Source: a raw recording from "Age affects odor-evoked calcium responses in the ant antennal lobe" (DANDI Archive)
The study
The authors image calcium in the antennal lobe of living clonal raider ants (Ooceraea biroi) during odour delivery, asking whether odour coding differs between young, nurse-like ants (about two weeks) and older, forager-like ants (about two months). Five general odorants, two alarm pheromones and paraffin oil solvent were given; odours were at 3% or 48%.

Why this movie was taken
It is one trial of many in that collection, not chosen for what it shows. A 20-day-old worker received 48% propionic acid, a general odorant, triggered from 2.4 to 7.4 s. GCaMP6s in Orco-positive olfactory sensory neurons reports calcium in their axons in the glomeruli (two-photon). Right antennal lobe; up is lateral, right is anterior, though the picture may be rotated or mirrored. Top row: mean of 4 planes 25-70 µm deep; bottom: 4 planes 85-130 µm. Left: fluorescence; right: dF/F against the first 3 volumes (dark grey no change, brighter a rise, black a fall). 40 volumes, 1.21 s apart, 0-47.18 s; 0.385 µm per pixel. Glomeruli outside these planes are missed. Planes were aligned in x and y only: depth shifts can cause flicker or mottling, and bleaching slow dimming. Contrast is set per row.

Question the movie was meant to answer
Does calcium in the antennal lobe change around the propionic acid stimulus in this young ant and, if so, where, when and for how long?

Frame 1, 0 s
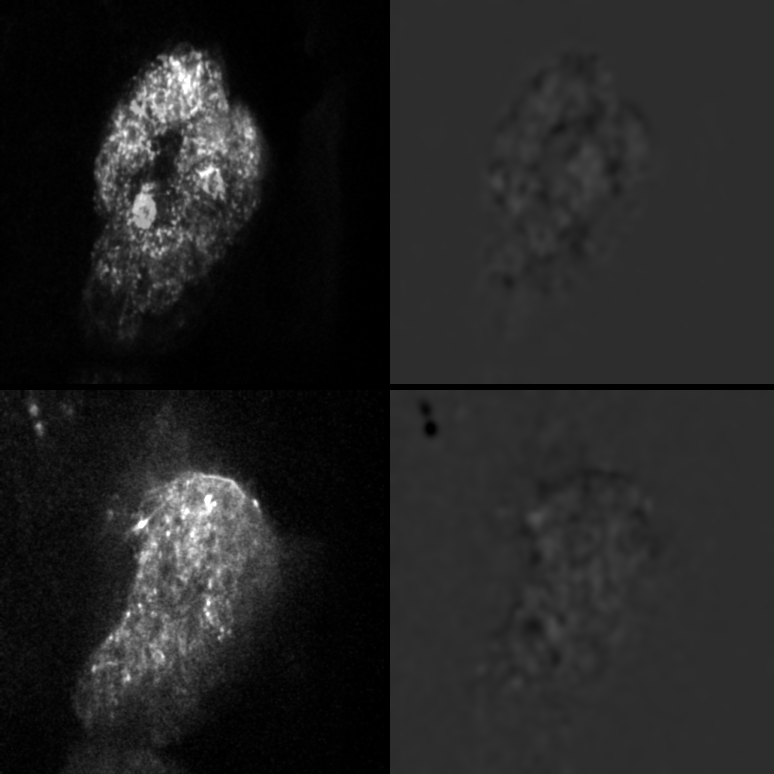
The axons of olfactory sensory neurons fill this antennal lobe, each carrying odour information from the antenna. In insects generally, neurons expressing the same receptor converge on one glomerulus, where they excite projection neurons and local interneurons. Orco is the co-receptor that the odorant-receptor family needs to form working channels. When an odorant opens those channels, spikes travel down the axons and calcium enters the terminals, driving transmitter release. GCaMP6s reports that calcium, so this is the lobe's sensory input, not its output. Propionic acid is a pointed test: insect acid detectors are typically ionotropic receptors that work with Ir8a rather than Orco (PMC8822749), so little excitation would be plausible. It need not be nil, because some Orco neurons of the ant Harpegnathos also express Ir8a (PMC11160473), and odours can also suppress the spontaneous firing of Orco neurons, as in flies (PMC5676773).

The lobe is now at rest, 2.4 s before the odour is triggered. Labelled axons form a dense, speckled neuropil at both depths, and the shallower planes hold two compact, strongly fluorescent clusters, probably glomeruli, beside a dark unlabelled core. Their resting fluorescence could reflect dense terminals, high GCaMP or raised basal calcium; it is not a response. dF/F shows only weak mottling without a glomerulus-shaped rise. The strong fall in two spots outside the deep neuropil is unlikely to be axonal signalling.

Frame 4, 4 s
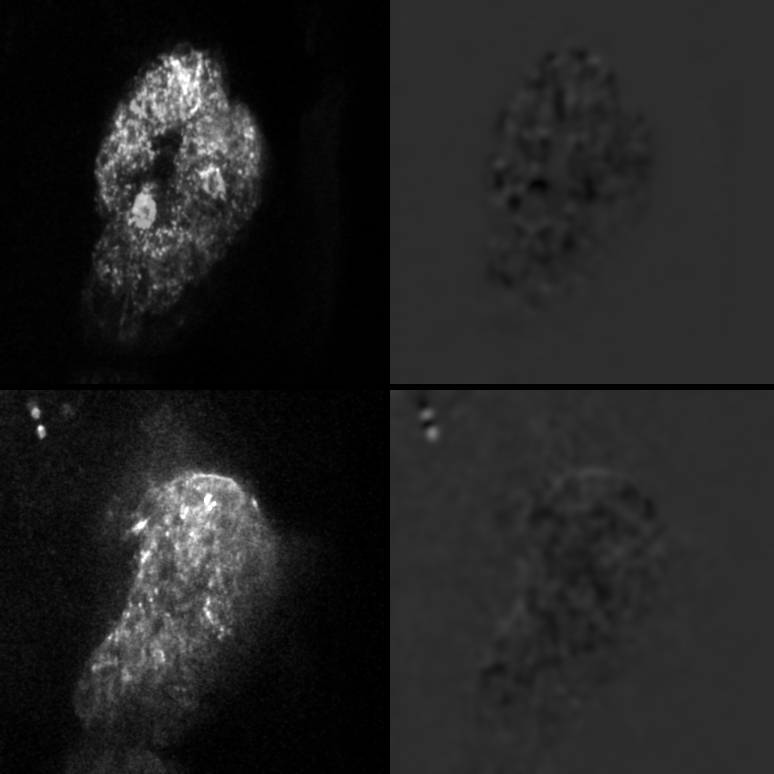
The sensory axons show no clear calcium response in the first 1.2 s or so after the propionic acid trigger. No glomerulus-sized patch of terminals rises in dF/F at either depth, and the two strongly fluorescent clusters hold their resting level. The small dips in the shallow neuropil near one cluster were already there at 1 s, before the odour, reversed at 2 s and have now returned, so slight tissue movement explains them better than odour-driven inhibition.

A faint, diffuse dip now spans much of the neuropil at both depths. Suppressed spontaneous firing could lower terminal calcium, but a depth shift or early bleaching is as likely, because the dip respects no glomerular borders. The two spots outside the deep neuropil now show paired rise and fall, as displaced objects would.

This does not yet mean the neurons are insensitive: odour must still travel to the antenna after the trigger, and GCaMP6s needs some hundreds of milliseconds to report strongly, so a late response remains possible.

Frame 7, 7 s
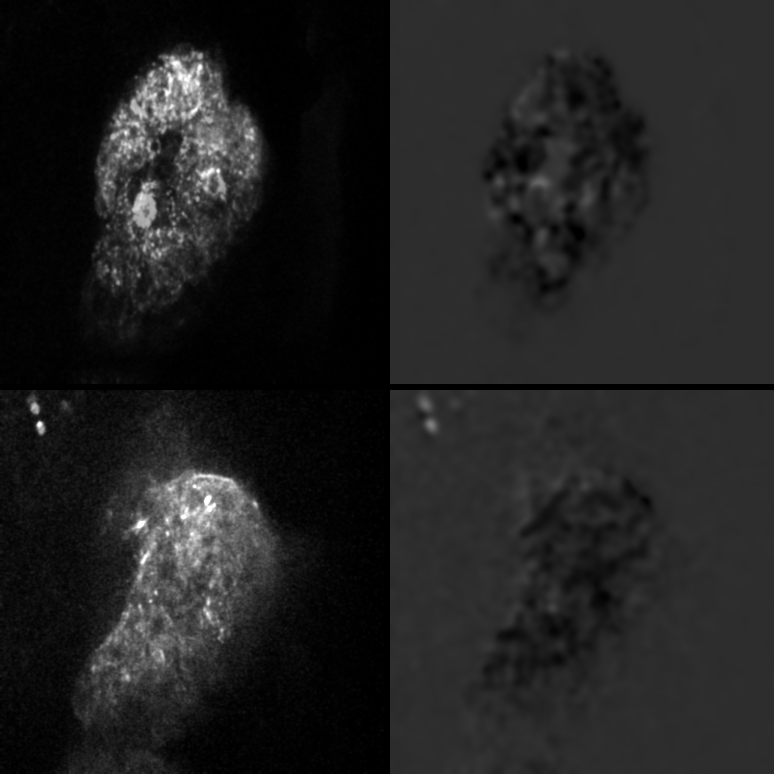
The sensory axons still show no convincing excitation by propionic acid, although the odour command has now run for almost 5 s. A calcium rise driven by sustained firing should fill a glomerulus and last over successive volumes, because GCaMP6s decays slowly. Instead, the shallow neuropil shows a fine mix of rises and falls at 5 s, a more even dip at 6 s and a different mottle at 7 s. Part of the latest rise lies near the unlabelled core, as if labelled tissue had shifted there, and the two strongly fluorescent clusters do not rise as units.

Beneath that flicker, terminal fluorescence slides down at both depths, by about 7-8% on average, while the larger bright cluster changes little. Odour-driven loss of spontaneous firing could do this. A small depth shift or bleaching could add to it, but bleaching alone should not spare one cluster so nearly.

Slow reporter kinetics now explain the missing rise less well. In this ant's 3-hexanone trial the deep terminals rose strongly by 5 s, so reporter and antenna worked there, but the shallow terminals responded only near 10 s. Detection through Orco-independent receptors would fit the lack of excitation but is untested; a late response remains possible.

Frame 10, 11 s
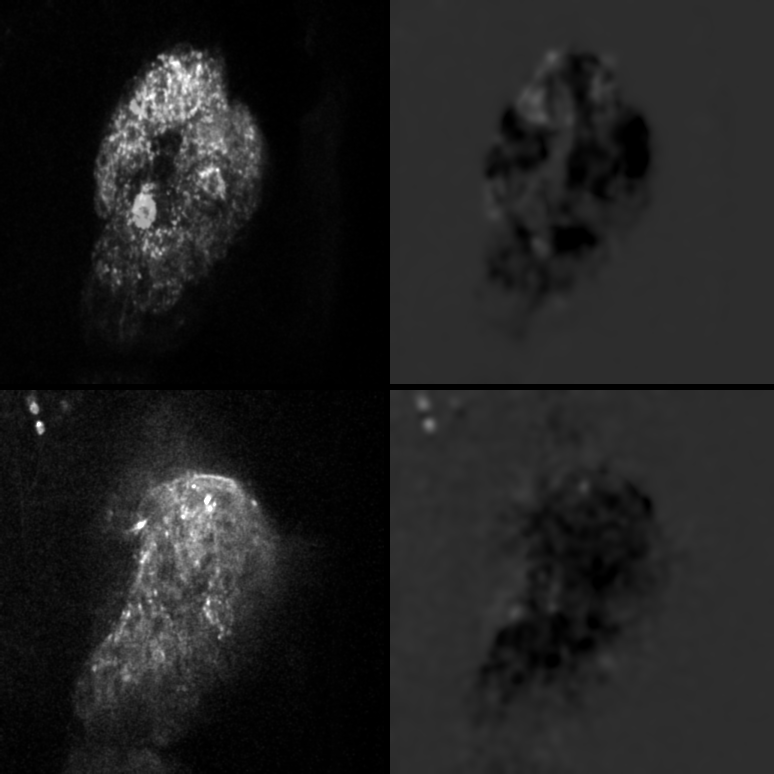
Fluorescence now falls in discrete parts of the shallow sensory neuropil, probably because many terminals hold less calcium, while none shows a strong rise. From 8 to 11 s, a glomerulus-sized patch at the anterior edge, near the smaller bright cluster, dims to almost 30% below rest, and patches flanking the unlabelled core deepen too. The deep neuropil has fallen by about 14%, more diffusely.

The fall strengthens after the odour command ended at 7.4 s. Lingering odour could suppress spontaneous firing in some Orco neurons (known in flies, PMC5676773), or GABAergic interneurons could reduce calcium entry at their terminals, as in other insects. Displacement alone explains it less well, because the puncta in most falling patches keep their arrangement as they dim, and the larger bright cluster stays at its resting level, which general bleaching would not allow. A repeat propionic acid trial in this ant develops a similar pattern of falls at the same time. Movement still adds flicker: a patch between and medial to the two bright clusters falls at 8 s, is partly broken up at 10 s and falls again at 11 s.

Two weak rises are candidates for excitation: one toward the lateral end, 10-15% above rest, and a smaller one at the posterior edge beside the larger bright cluster, clearest at 8-10 s.

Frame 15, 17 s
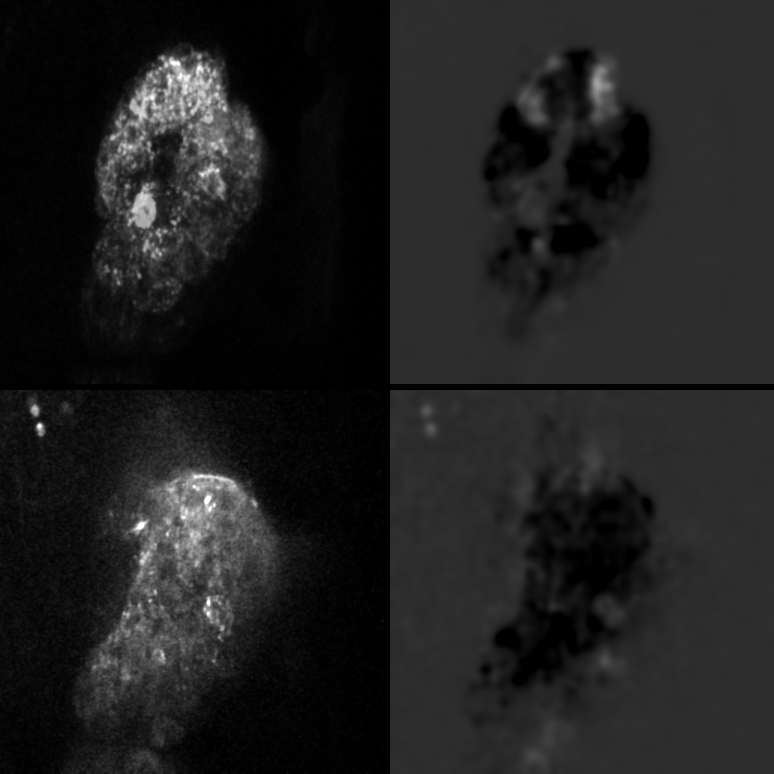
The shallow sensory terminals reach their deepest fall at about 13-16 s, averaging 15% below rest, and do not recover in the first 10 s after the odour command ended. The falls flanking the unlabelled core and at the anterior edge, about a third below rest at the edge, deepen and merge until about 15 s, then largely hold. The patch between and medial to the two bright clusters falls by almost half, while the larger cluster keeps its resting fluorescence. Most falling patches still show the same puncta, only dimmer, so reduced calcium in a large set of terminals is a better reading than tissue leaving the planes.

The lateral end gains two patches of rise on either side of a falling strip; the more strongly rising one builds from about 12 s to roughly 50% above rest. Its puncta change pattern as it grows, so it could be terminals switching on or new tissue entering the planes. Its lateness does not exclude odour: in this ant's 3-hexanone trial the shallow terminals also began to rise strongly only near 10 s.

In the deep neuropil, small ring-like structures that were faint at 11 s stand out, one lying where a round dF/F rise has appeared since 12-13 s. Excitation of one glomerulus or a slight depth shift could reveal it, and neither rise is yet a secure propionic acid response.

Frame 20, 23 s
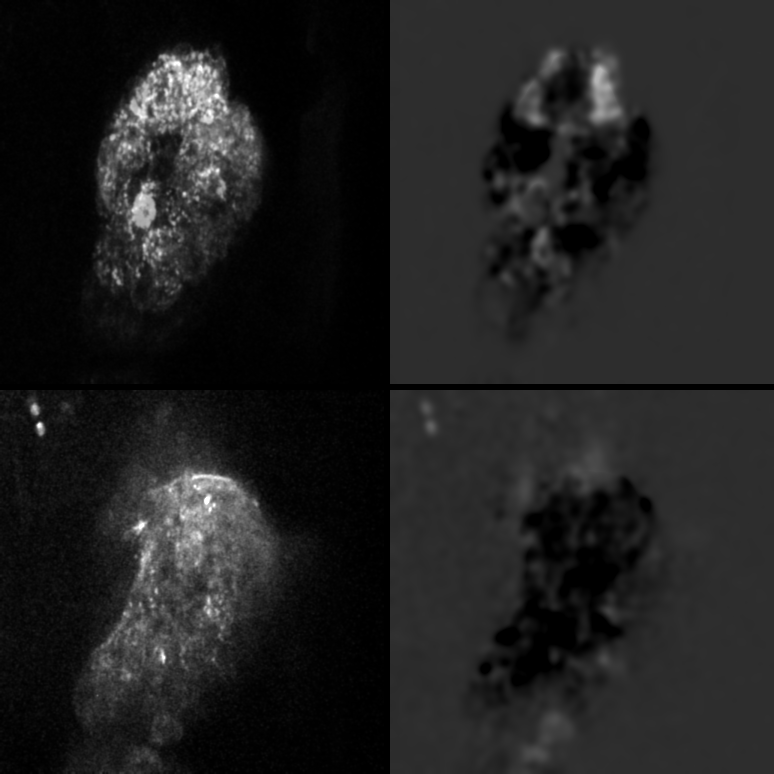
Part of the sensory neuropil now starts to recover, almost 16 s after the command ended. The anterior edge eases from about 33% to 23% below rest, and the shallow average from 15% to 7%. Recovery is uneven: the patch between and medial to the two bright clusters stays near half its resting signal, the posterior flank of the core sinks further, and the stronger lateral rise grows to about 60% above rest. A slow return at the edge suits suppression wearing off as odour clears, whereas bleached reporter would not come back within seconds. The growing rises lift the average too, so it is not a pure measure of recovery.

Movement shows in what flickers on top. Small rises around the larger bright cluster and medial to it appear by 19 s, weaken at 21 s and return by 22-23 s. The round deep rise does roughly the opposite: it is nearly lost at 19 s, visible at 21 s and weak again at 23 s, as its ring-like structure breaks into separate puncta. Such opposed changes at two depths suggest that the brain shifts slightly through the planes, perhaps driven by haemolymph pumping or muscle activity. The deep neuropil stays about 17% below rest without recovery.

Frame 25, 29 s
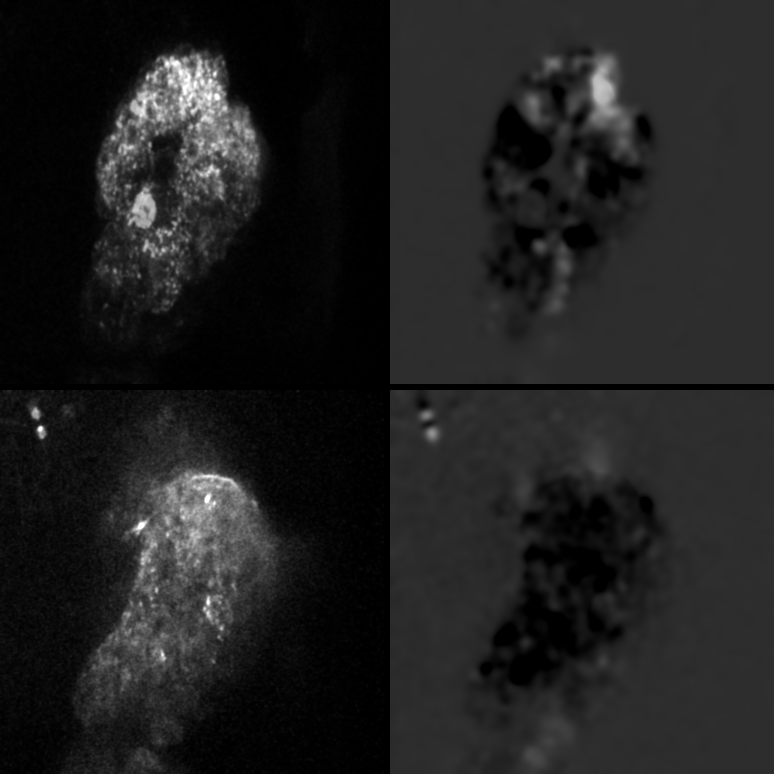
The anterior edge of the lobe completes its return to rest by 29 s, just as the whole lobe changes within one volume in what looks like movement rather than a late odour response. At 28 s the anterior edge was still about 11% below rest after a steady recovery; the jump brings it to baseline, so the last step is partly movement.

At 29 s the weaker lateral rise shrinks to a compact patch, while the stronger one stays intense, about 90% above rest. Rises around the larger bright cluster are lost, and the medial neuropil falls except for a narrow rising strip. The unlabelled core changes outline as the deep neuropil loses distinct puncta, and the two spots outside it again pair rise with fall. Axon firing would not displace those spots, so the brain probably jerked, perhaps from a muscle contraction.

The falls posterior to the core and between the bright clusters survive the jump, each about a third below rest. Lasting suppression there is possible: the same ant's deep terminals were still strongly active at this time in a 3-hexanone trial, so a 48% odour can act for long after its command. The puncta between the clusters are rearranged by the jump, however, so that patch cannot be read as calcium alone.

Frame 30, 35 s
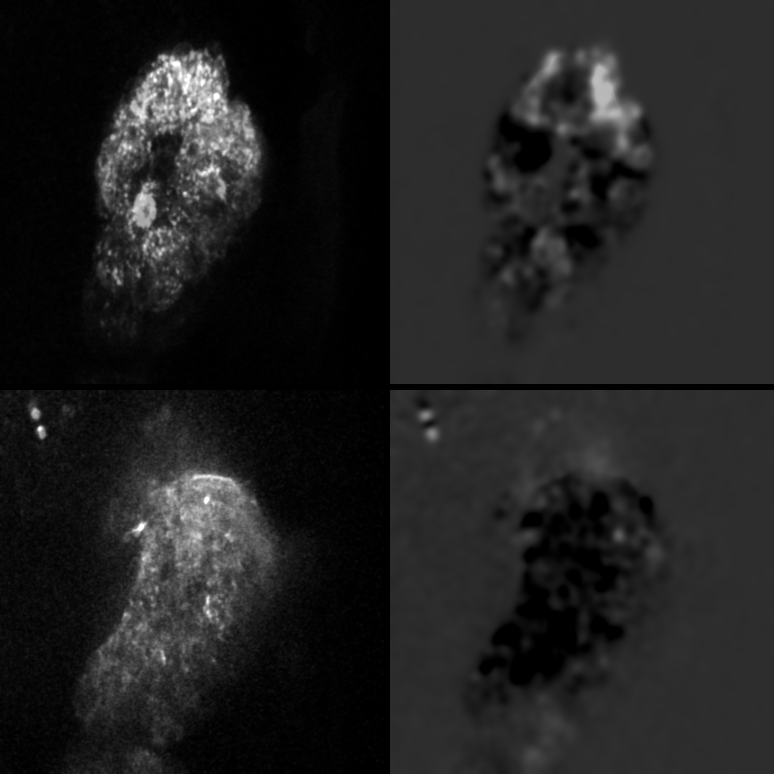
The shallow terminals regain their average resting fluorescence by about 33-35 s, while the lobe settles from the 29 s jerk. The anterior edge, once a third below rest, now stands about 10% above it, and the patch between and medial to the bright clusters climbs from about 35% to 26% below rest. Bleaching cannot reverse in this way; suppression wearing off can, although rising patches elsewhere also lift the average and settling tissue blurs the count.

By 31-33 s the weaker lateral rise has regained its extent beside the falling strip, and the smaller bright cluster is sharply outlined again by 35 s. Tissue sliding back into the planes explains this rapid restoration better than separate receptor populations resuming together without a new stimulus.

Just medial to the larger bright cluster, the narrow rising strip gives way by 31 s to a round, glomerulus-sized rise of about 10% that holds to 35 s. Spontaneous activity in one glomerulus is possible, but rises came and went there before the jerk, so re-entry is likelier.

The fall posterior to the core persists at about a third below rest, and the deep neuropil stays about 18% down. These regions do not share the recovery seen at the anterior edge.

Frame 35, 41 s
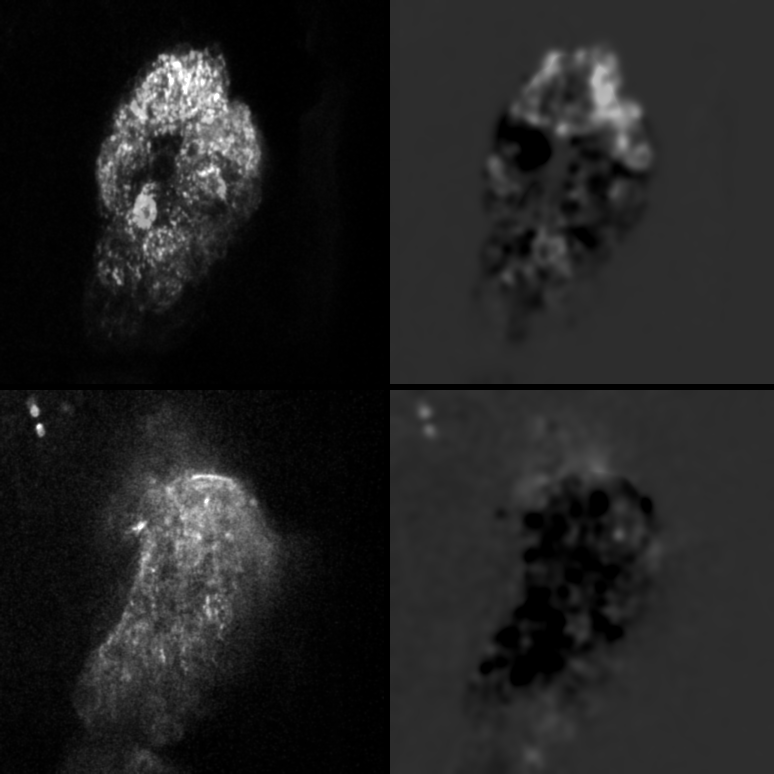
The sensory axons hold a mixed state more than 33 s after the odour command ended, with no new transient. Most of the shallow falls have eased: the patch between and medial to the bright clusters is now about 17% below rest, after a low of nearly half, and the anterior edge is almost 20% above. The fall posterior to the core, about a third below rest, and the stronger lateral rise, some 75% above, hold almost unchanged. Such persistence fits tissue resting at a new depth, but it does not exclude an odour effect: in this ant's 3-hexanone trial, deep terminals were still strongly active at this time after the same 5 s command.

Smaller features keep shifting. The round rise medial to the larger bright cluster is solid at 35 s, ring-like at 39 s, fuller at 40 s and broken again at 41 s. Real firing should lift and decay across a glomerulus as a unit, so movement through the planes explains this better than spontaneous activity. The fall near the smaller bright cluster shrinks into scattered dips as the neighbouring anterior edge rises.

The deep neuropil stays about 17% below rest. Steady bleaching fits poorly, because most of that loss came before 13 s; lasting suppression or a changed depth remains possible.

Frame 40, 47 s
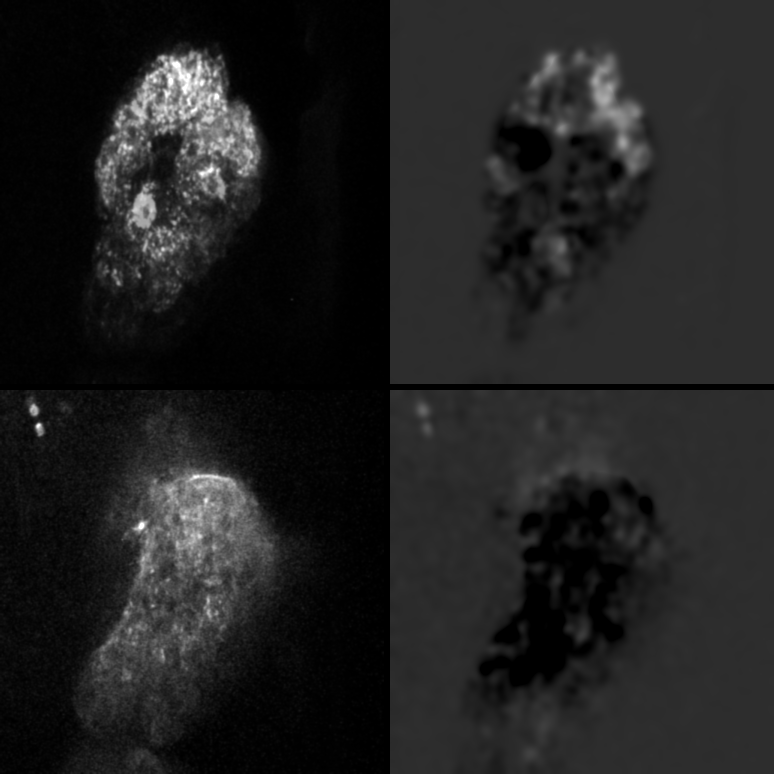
The sensory axons end the recording with the shallow average back at rest, almost 40 s after the odour command ended, but with local changes left behind. The shallow patches that fell most at 12-16 s now average about 1% below rest. The fall posterior to the core still stands about a third below, the deep neuropil about a fifth below, and the lateral rise has eased from about 90% at its peak to 60%.

The rise medial to the larger bright cluster alternates between a ring at 42 and 46 s and a looser patch at 44-45 and 47 s. Terminals moving in and out of the planes explain that better than repeated firing.

No strong excitation of Orco neurons followed the command promptly. A delayed, slowly reversing drop in terminal calcium is the best-supported response: its puncta mostly stayed in place as they dimmed, and a repeat propionic acid trial in this ant gave a similar map and time course. Inhibition by the acid at the receptors or through GABAergic interneurons would fit; acid-triggered movement could add to it. The lateral rise also recurred, so delayed excitation remains possible there. Ionotropic receptors outside the labelled axons could still carry the main acid signal. Solvent trials and a calcium-insensitive label would be needed to prove suppression.

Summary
In this antennal lobe, Orco-positive sensory axons bring odour information from the antenna to glomeruli. GCaMP6s reports calcium in their terminals, where it would drive transmitter release. At 0 s the terminals were at rest, with two strongly fluorescent clusters in the shallow planes. Through the odour command (2.4-7.4 s) no glomerulus rose strongly as a unit; fluorescence instead slid down by 7-8% at both depths under fine movement mottle.

From 8 to 15 s, falls deepened around the unlabelled core, between the bright clusters and at the anterior edge, reaching a third to a half below rest, while the larger bright cluster held steady. From about 12 s a lateral patch rose, to 90% above rest by 29 s. The anterior edge recovered from about 18-23 s, and the shallow average was back at rest by 33-35 s. The fall posterior to the core, the deep dip and much of the lateral rise lasted to 47 s. A jerk at 29 s and smaller flicker were movement. Slowly reversing loss of terminal calcium, with movement superimposed, explains this better than displacement and bleaching alone.

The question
Probably yes, but mainly as a fall. Calcium signal drops in many shallow terminals, strengthens just after the command, is deepest at 13-16 s and mostly recovers over the next 20-30 s. The puncta largely keep their arrangement while they dim at 8-15 s, which displacement would not allow, and the later recovery excludes simple bleaching. A repeat propionic acid trial in this ant reproduces the map and timing, and two other ants show falls at a similar time, though with little recovery. A 3% isopropanol trial in another ant does not show the sustained early fall. This ant's 48% 3-hexanone trial instead shows a large rise that is deep by 5 s, shallow near 10 s and still present at 47 s, so late and lasting changes are possible here. No strong, prompt excitation appears. Weak rises at the lateral end and posterior edge, and the later lateral rise, recur in the repeat and may be excitation, but movement is not excluded. Without a solvent trial, acid-triggered movement or a non-calcium effect on the reporter remains possible.

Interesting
1. The anterior edge falls by a third, then returns to rest and overshoots, while the flank posterior to the core stays down to 47 s. Different receptor populations may be suppressed for different times (moderate confidence in the reversible fall, low in the lasting one). Acid could close constitutively active receptors, as some odours do in flies (PMC5676773), or recruit GABAergic inhibition at the terminals. Recording antennal spikes, GABA-receptor blockers and a calcium-insensitive label with depth correction would separate these; a pH reporter would test whether acid dims GCaMP directly.

2. The two bright clusters stand out at rest, and the smaller often looks like a rim around a dimmer centre (7 and 47 s). Sensory axons may end mainly in the glomerular cortex, with dense terminals or high basal calcium. The rim is moderately secure, its cause uncertain. The larger cluster barely changed while its neighbours fell, so it may lack the acid-sensitive population. Staining for GCaMP and synapses would test innervation; silencing the antenna would test basal activity.

3. The lobe jerks at 29 s and partly settles back. Muscle contraction or haemolymph pumping could move it; movement is fairly secure, its source a guess. Faster volumes with simultaneous video of antennae and mouthparts, or muscle recordings, would show the source.

